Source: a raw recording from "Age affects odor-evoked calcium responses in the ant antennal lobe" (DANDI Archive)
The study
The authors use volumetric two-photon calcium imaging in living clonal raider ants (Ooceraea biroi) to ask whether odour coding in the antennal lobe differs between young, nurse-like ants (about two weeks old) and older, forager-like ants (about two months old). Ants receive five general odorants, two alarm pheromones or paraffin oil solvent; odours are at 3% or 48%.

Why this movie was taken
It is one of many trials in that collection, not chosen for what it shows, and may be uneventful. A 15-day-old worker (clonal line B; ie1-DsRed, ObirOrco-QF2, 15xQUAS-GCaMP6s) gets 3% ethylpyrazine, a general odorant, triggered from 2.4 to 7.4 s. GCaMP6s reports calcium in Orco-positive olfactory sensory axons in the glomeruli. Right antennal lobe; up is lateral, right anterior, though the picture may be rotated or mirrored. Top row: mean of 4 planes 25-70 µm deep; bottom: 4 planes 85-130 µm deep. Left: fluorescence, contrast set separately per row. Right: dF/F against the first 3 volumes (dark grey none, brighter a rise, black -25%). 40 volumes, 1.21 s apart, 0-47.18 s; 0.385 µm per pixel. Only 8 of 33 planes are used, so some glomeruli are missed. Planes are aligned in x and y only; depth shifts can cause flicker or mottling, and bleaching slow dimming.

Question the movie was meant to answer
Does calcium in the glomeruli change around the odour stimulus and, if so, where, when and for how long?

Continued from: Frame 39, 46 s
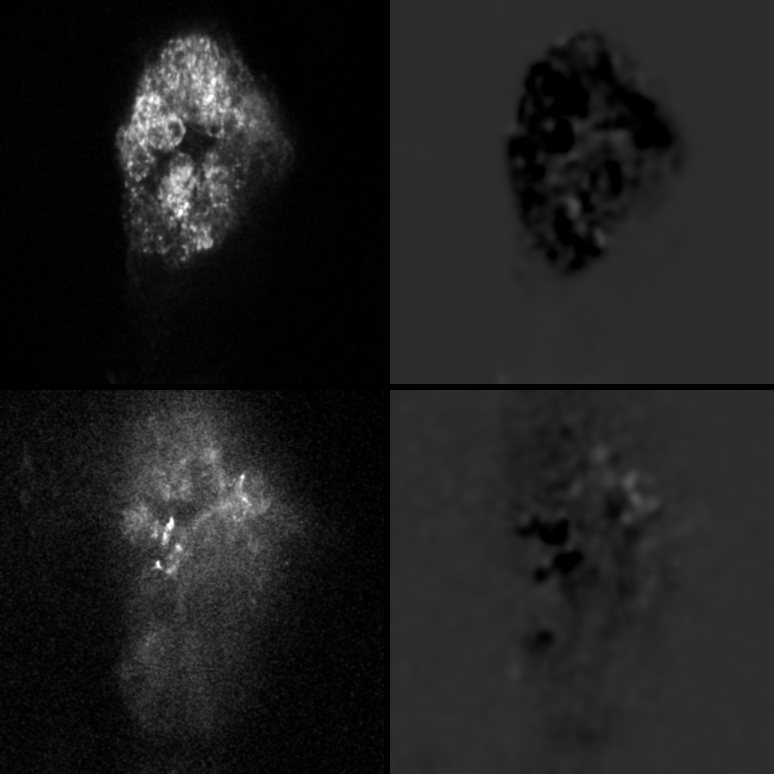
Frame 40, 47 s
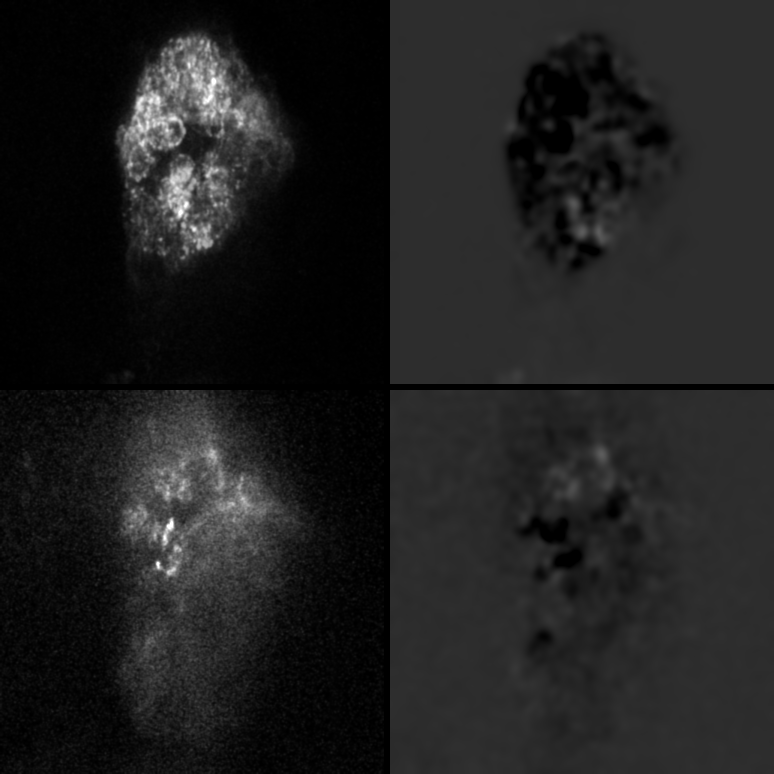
The antennal lobe rocks once more about 40 s after the odour command ends, and the movie closes with the anterior tip, the best ethylpyrazine candidate, no longer above rest. The deep anterior axon bundle loses its 46 s rise and dips partly below baseline, while the shallow anterior tip recovers only part of the way and the faint structure beyond the medial end strengthens, the same pairing as at 40 s. Calcium from any odour-driven firing has therefore probably cleared, though bleaching also lowers the tip. Deep lateral glomeruli brighten, but mostly along rims that sharpen in the same volume, so axon terminals moving into the planes are likelier than new firing. A few shallow medial terminals also rise beside dark neighbours, no more than in earlier fluctuations.

Dark patches at both depths persist, as a lasting offset plus bleaching would leave them. Their presence does not show which ethylpyrazine receptors were silent: responding glomeruli may lie in the omitted planes, or movement may have hidden a small response.

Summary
In the clonal raider ant, Orco-containing receptor channels excite sensory neurons in the antenna. Their axons converge by receptor type on glomeruli of the antennal lobe, where spikes admit calcium that GCaMP6s reports. Before the odour (0 s), the axon terminals hold a resting signal in packed shallow glomeruli and a few compact deep ones. The lobe already appears displaced by 2 s and shifts again at 6-8 s, during and just after the ethylpyrazine pulse. A band of terminals at the shallow anterior tip brightens briefly at 6 s, then by about two thirds at 8-11 s. It stays mostly raised until about 33 s, apart from dips when the lobe shifts, and is gone by the end. A deep central cluster brightens abruptly at 11 s, stays bright in changing form to 25 s and ends below its starting level. From 34 s the lobe rocks on every volume. Posterior-lateral shallow glomeruli dim steadily, probably from a lasting depth offset plus bleaching.

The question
The movie gives a probable but not proven answer. The anterior tip is the best response site: it first rises at 6 s, is clearly up from 8 s, about 1 s after the odour command ends, and fades over some 25-30 s. Its deep neighbours are raised too. The same anterior band rises in another ethylpyrazine trial in this ant, and a similar anterior patch rises from about 5 s in two other ants given this odour; it shows no lasting rise with ethanol in this ant or with paraffin oil in another. Those two ants also show a broad deep rise of about 40%, absent here, though depth drift may contribute to it. Movement strongly modulates the tip, so its onset, size and duration here are uncertain, and these are few trials. The deep central rise is not repeated in this ant's other ethylpyrazine trial and changes shape, so movement is likelier there. The anterior rises at 39-46 s alternate in opposite directions at the two depths, which fits displacement. A small response elsewhere, or in omitted planes, remains possible.

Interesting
1. The anterior tip's rise outlasts the odour command by tens of seconds. Lingering odour, sustained receptor firing or an odour-linked shift of the brain could explain it. My confidence in a calcium contribution is moderate. Repeated solvent and odour trials with a calcium-independent label, three-dimensional alignment and a measurement of odour at the antenna would separate these.

2. The brain rocks with a regular two-volume alternation at 34-47 s: the deep anterior bundle and the shallow tip change in opposition. This could reflect haemolymph pumping or muscle contraction. I am confident of movement, but not of its cause or true rhythm, which the volume rate may alias. Fast single-plane imaging of a calcium-independent label, with muscle recordings, would test this.

3. Several shallow glomeruli have bright rims around dimmer centres throughout. In most honeybee glomeruli, sensory axons end in the cortex and leave the core free (PMC3807565), so the same may hold here. My confidence is moderate, because depth shifts change the outlines. High-resolution stacks with presynaptic and projection-neuron labels would test it.

4. The deep central cluster is far brighter than its surroundings and goes from filled at 11 s to partly hollow at 39-47 s. Its axons may be unusually dense, reporter-rich or tonically active. Movement probably explains the reshaping. A stable reference dye would test the change, and acute block of sensory firing would test tonic activity; orco mutants would not, because ants lacking Orco lose many receptor neurons during development (PMC11160473).

